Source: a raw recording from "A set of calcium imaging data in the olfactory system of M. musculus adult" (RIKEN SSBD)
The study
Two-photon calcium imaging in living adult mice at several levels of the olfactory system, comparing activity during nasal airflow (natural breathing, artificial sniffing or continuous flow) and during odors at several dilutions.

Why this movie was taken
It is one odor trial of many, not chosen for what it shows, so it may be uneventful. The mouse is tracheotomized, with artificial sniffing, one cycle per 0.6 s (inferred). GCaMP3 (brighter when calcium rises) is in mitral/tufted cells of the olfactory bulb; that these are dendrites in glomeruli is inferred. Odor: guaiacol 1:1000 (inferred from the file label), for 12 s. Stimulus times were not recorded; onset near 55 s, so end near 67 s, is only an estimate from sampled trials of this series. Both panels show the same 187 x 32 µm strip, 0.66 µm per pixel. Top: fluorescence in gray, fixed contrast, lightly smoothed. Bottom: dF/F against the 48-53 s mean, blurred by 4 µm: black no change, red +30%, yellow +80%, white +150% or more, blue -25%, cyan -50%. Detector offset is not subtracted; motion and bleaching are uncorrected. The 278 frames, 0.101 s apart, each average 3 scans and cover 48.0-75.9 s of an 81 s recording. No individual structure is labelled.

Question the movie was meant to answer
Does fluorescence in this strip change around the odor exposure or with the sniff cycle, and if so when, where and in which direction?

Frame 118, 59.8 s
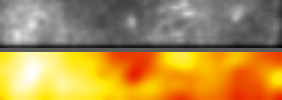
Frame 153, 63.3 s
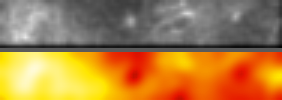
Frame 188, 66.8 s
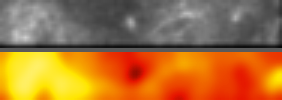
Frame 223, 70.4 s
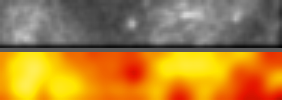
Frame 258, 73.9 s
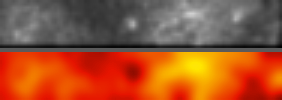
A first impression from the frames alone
Both glomeruli sag and then rebound in sequence, the first above its earlier plateau. The first glomerulus falls from about +110% at 64.9 s to +99% at 66.8 s, then reaches +121% at 68.1 s; the second turns up from +51% at 67.3 s to +65% by 69.7 s. Three other trials reportedly show the first's upturn 11.2-11.9 s after onset. Besides an off-response or lifted inhibition, falling concentration could pass back through a more effective range if high concentration had partly silenced receptors or the circuit. The sag before the upturn makes a simple flow step less sufficient.

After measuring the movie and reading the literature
Two smell-processing spots brighten again near odor end
About 12 seconds after a strong smell reached a mouse's nose, near when it should have been switched off, two neighbouring spots of smell-processing nerve fibres that had been fading brightened again for a few seconds, in all four trials of this one field; why they did so is untested.

The cause of this rebound is untested. There are no valve times, odor traces, blank trials or other durations, and the one test I could run on concentration, sniff phase, came out against the favoured account.

The rebound itself is secure. Mitral and tufted cells in two neighbouring glomeruli answer a strong, 12 s guaiacol exposure differently. The right one (R) peaks within a second and declines; the left one (L) reaches half of its maximum only after about two seconds and holds a weakening plateau. About 12 s after onset both turn upward, in 4 of 4 trials of this field. The reader's numbers are right: in the color panel L goes 111, 100, 122% and R turns from 52 to 66%. L gains 35-48 points in 1.5 s, while no comparison window exceeds +5. Onset differs by up to 0.8 s between trials and the upturn moves with it. Averaging three scans per frame could not create this.

L leads R in 4 of 4 trials. By whole sniffs R seems one sniff late, but frame by frame the lag is only 0.2-0.5 s. R's main rise comes with its next sniff-driven upstroke, so one event near +12 s, met by R at its next inhalation, could explain the order. L's sniff modulation then shrinks and R's grows; L fades while R stays strongly sniff-driven six seconds later.

Two corrections. L rises above its level just before the upturn, but against its earlier maximum it is about equal in two trials and lower in two. And the "sag" is mostly the end of a longer decline.

An odor-offset response is likely (about 80%). Falling concentration passing back through a better range is plausible (about 45%): lingering sniff-locked drive and a slower L that leads both fit. Against it, R's sniff phase barely moved, though weaker odor should act later, and adaptation explains R's decline too. Release from inhibition (25%) and a valve-related flow or concentration bump (20%) remain. A bright spot between the glomeruli brightens by about 4-11%, so a small focus or glow contribution is possible, though it would not give different timing and opposite sniff changes in L and R. Receptor silencing cannot be told from inhibition.

The nearest paper I opened describes offset-responding neurons around glomeruli, with the duration test missing here. Concentration-change cells mostly go down on decrements. What may be new is a rebound on top of a sustained mitral/tufted response, with a short, repeatable lag between two glomeruli. The source paper could not be opened. It is a robust, modestly interesting response in one field, with its mechanism open.

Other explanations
(a) Lifted lateral or cortical inhibition at offset, without passing through a better concentration (about 25%). For: fast upturn, filled troughs in L. Against: nothing decisive. Simple mutual inhibition of L and R is unlikely, since both rise together between about +12.7 and +13 s.
(b) Valve or flow step, or a brief concentration bump on switching (about 20%). For: timing near presumed closure; a single common event near +12 s with R waiting for its next inhalation would give the observed order. Against: pre-odor airflow modulation is only 2-5 points; sniff modulation changes oppositely in L and R; R's rise lasts seconds. Cannot be excluded without flow or PID traces.
(c) A response timed from onset (about 5%). All exposures are 12 s, so untestable.
(d) Focus or motion, scatter, display (about 5%). For: the bright spot brightens about 4-11% in 4/4, comparable with L's and R's relative rise of about 10-20%, though glow from around it could do this. Against: 4/4 locked to onset, different timing in two places, opposite sniff-amplitude changes, little change at the right edge.
(e) GCaMP3 near-saturation could flatten L's sniff modulation and hide its size; it cannot by itself cause a rise.

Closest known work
Nearest: PMC3578271 (passages opened). Two-photon mouse bulb; juxtaglomerular neurons respond at odor offset, and latency grows with odor duration. Same: offset calcium rise, with the duration test missing here. Differs: separate OFF cells, brief pulses. Left as new: a rebound on top of a sustained mitral/tufted response after a long, strong odor, in two glomeruli with a short, repeatable lag.
PMC11908152 (passages opened): mitral/tufted glomeruli often respond less at higher concentration, more so if sensitive; attributed to inhibition. Gives the non-monotonic curve needed; no falling-concentration rebound in the passages read.
PMC6397952 (passages opened): mitral/tufted cells signal sniff-to-sniff concentration change; 46/49 responses rise with increments and fall with decrements, opposite to this case.
PMC7198493 (passages opened): receptor neurons lacking one or both copies of OMP fire less or fall silent under strong drive and recover slowly; wild type largely stable, so weak support for receptor silencing.
PMC8059884 (passages opened): glutamate input to mitral/tufted glomeruli adapts, facilitates or is suppressed, matched by calcium; no post-offset rise above the sustained level in the passages read.
PMC3610170 (passages opened): apparent offset responses in awake mice can come from sniff bursts; unlikely here, sniff period fixed at 0.601 s.
PMC4585128 (passages opened): habituation after 30 s odor; no rebound in the passages read.

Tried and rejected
Clock-locked artefact: rejected, the upturn follows 0.8 s of onset jitter. Random slow fluctuation: rejected. Beat between frame rate and sniff: rejected, cycle means and sinusoid-fitted means agree, and the sniff period is 0.601 s before and during odor. Lag of one full sniff: tested frame by frame and narrowed to 0.2-0.5 s. Phase shift expected of falling concentration: not found at useful size in R, unreliable in L. "Above the earlier plateau": rejected as a general statement. Raw data: each frame averages 3 scans (0.1 s), smooths and fixes contrast. This can blur lags to about 0.1 s, and the 48.0-75.9 s excerpt hides the late return to baseline, but neither would make a 35-48 point rise locked to onset in 4/4. No projection is described in the record. Source-paper search failed; search budget ended at a check.

